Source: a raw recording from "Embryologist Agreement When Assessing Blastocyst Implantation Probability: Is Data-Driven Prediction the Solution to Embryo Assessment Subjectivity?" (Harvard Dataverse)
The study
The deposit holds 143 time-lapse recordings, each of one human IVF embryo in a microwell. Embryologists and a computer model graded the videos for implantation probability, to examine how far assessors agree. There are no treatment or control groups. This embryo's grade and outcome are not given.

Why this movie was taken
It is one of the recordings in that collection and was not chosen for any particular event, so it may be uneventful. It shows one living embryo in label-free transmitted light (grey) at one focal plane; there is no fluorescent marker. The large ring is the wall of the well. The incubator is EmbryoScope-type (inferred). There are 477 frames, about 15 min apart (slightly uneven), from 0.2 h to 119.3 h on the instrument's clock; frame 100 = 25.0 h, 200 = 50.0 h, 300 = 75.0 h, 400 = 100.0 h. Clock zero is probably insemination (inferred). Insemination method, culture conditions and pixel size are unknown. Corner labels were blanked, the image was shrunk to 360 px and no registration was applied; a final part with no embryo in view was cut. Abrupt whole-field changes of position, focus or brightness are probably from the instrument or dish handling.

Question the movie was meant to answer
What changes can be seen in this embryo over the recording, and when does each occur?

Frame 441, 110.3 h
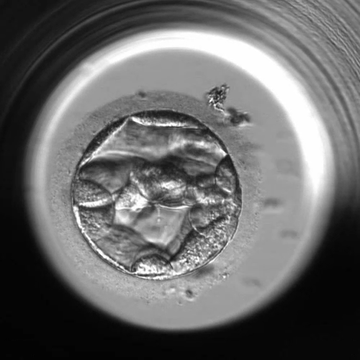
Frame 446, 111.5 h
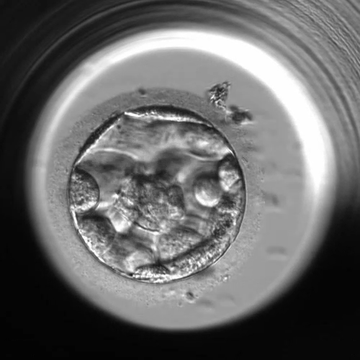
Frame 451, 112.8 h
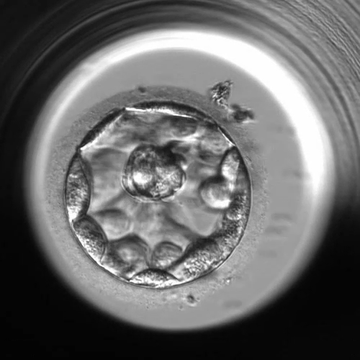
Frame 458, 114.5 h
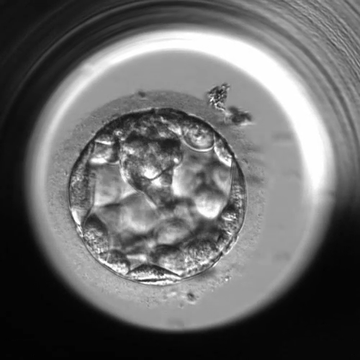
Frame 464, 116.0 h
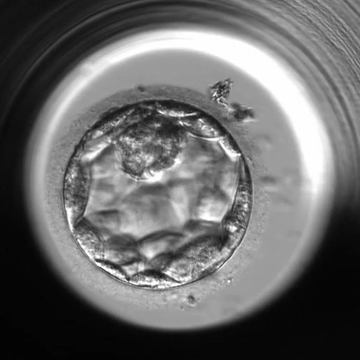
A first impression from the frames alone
Inner cell mass candidate moves across the cavity and settles on the opposite wall. Seen: the cluster sits low in the cavity at 111.5–112.3 h, lifts as a ball by 112.8 h, reaches the upper wall by 113.8 h, is drawn out toward the lower cells during the collapse at 114.3–114.8 h, and ends as an upper mound at 116.0 h. Lower granular wall cells stay in roughly the same place, which argues against large in-plane rotation. Inference: the final attachment may be chosen late by which tethers survive pressure, rather than by where the inner cells began. Tilting toward or away from the viewer could mimic part of the movement.

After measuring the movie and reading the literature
Bridging inner cells gather onto one wall
In this human embryo a clump of inner cells slung across the fluid cavity rounded into a ball and moved from the middle of the cavity to the upper wall in about two hours, and one other embryo did something similar toward its lower wall.

What cannot be tested here comes first. The recording is one focal plane, compressed and sampled every 15 min, without lineage marker or force measurement. Projection could turn a tilt into apparent travel, so true three-dimensional relocation is inferred. The comparison is small: this embryo and one other show a cluster clearly, and two recordings show none that can be followed.

At 106-109 h the presumptive inner cell mass is not a mound on one wall. It is a column or clump, centred slightly above the middle of a cavity crossed by bridges. After a partial collapse at about 108 h it comes to lie at or just below the middle. During 436-444 the texture of the whole rim is replaced, so the embryo may have rolled and this small descent cannot be called true movement.

The rise is better founded. From 112.0 to 114.0 h the cluster's centre goes from about +0.1 to -0.45 embryo radii while it turns from a blurred, flattened mass into a sharp ball. Drift and in-plane rotation are excluded. The lower rim keeps its pattern as in quiet hours, and nine landmarks move at most about 0.10 radius after correction for expansion, although three tracks have poor steps. Against this, some upper and off-plane features drift upward with the cluster and the upper rim changes at 452-458; slight tilt is likely not zero.

'Opposite wall' does not hold: the cluster was never seated on the lower wall. The collapse at 114.3-114.8 h follows arrival and so did not cause it; the tail then drawn out may show a remaining lower tether.

The best reading is one-sided release followed by rounding toward the remaining contact. WDJG_842 supports it: a cavity-spanning column leaves the upper-left side from about 109.4 h on lengthening strings and settles on the lower wall. But its lower end had already reached that wall, which speaks for retraction to an existing side rather than a late choice of a new one. That tethers surviving pressure choose the final site is therefore not shown in either embryo.

Strings between inner cell mass and wall are well described in human blastocysts; PMC10366360 is the nearest paper opened. Cavity forces are already held to separate a loose inner cell mass. What may be new is only the timed release and gathering, in two embryos. The source paper could not be opened. Multi-plane stacks would decide between release and tilt.

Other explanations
1. Out-of-plane tilt, cluster fixed to an unseen near or far wall (0.3). For: rim replaced at 436-444; upper rim changes at 452-458; some upper and off-plane features drift up by 0.04-0.10 R. Against: half a radius of travel needs roughly 30 deg of tilt (inference), but lower rim and landmarks persist at 446-454, and the cluster changes shape. It may explain the descent before 446. Only multi-plane data can exclude it.
2. Cluster always attached above and only shortened, with no change of site (0.1). For: stalk above; position slightly above centre at 106-109 h. Against: its upper edge also moves, not just its lower edge.
3. Drift or in-plane rotation (<0.03): excluded by checks.
4. Pull from the collapse (<0.05 for the rise): the collapse starts after arrival.

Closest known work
Nearest opened: PMC10366360 (selected passages): human time-lapse; strings between inner cell mass and mural trophectoderm in 81% of blastocysts, from expansion on. Same: cluster-to-wall links in label-free time-lapse. Differs: the passages read cover prevalence, transport and outcome, not relocation. Left as possibly new: the timed one-sided release and gathering onto one wall, in two embryos.
PMC11532623 (selected passages): review; cavitation, fluid accumulation and collapse/re-expansion can separate a loose inner cell mass (citing Payne 2007, Mio and Maeda 2008). Same: cavity forces on inner cells. Differs: splitting, not gathering.
PMC9366165 (selected passages): strings in 1,002 of 1,267 cycles and outcome; no relocation in the passages read.
Ebner 2020: seen only as a citation, not opened. PMC6912163 (mouse lumen): abstract only, a check.

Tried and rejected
Template tracking of the cluster (correlations 0.5-0.7) and of the WDJG cluster (locked onto unrelated texture): not used for distance. Automated blob before 428, at 428-430 and around 443-447: caught wall cells or only part of the cluster; replaced by reading on a grid. Whole-rim rotation alone gave zero shift through 436-444 although texture was being replaced, so arc-wise correlation was added. My earlier draft put the cluster clearly in the upper half at 107 h and landmarks within 8 px (WDJG 14 px); a check did not bear these out and they are withdrawn. Ten literature searches (15, 16, 17, 22, 23, 24, 27, 28, 30, 31) found no account of this relocation.

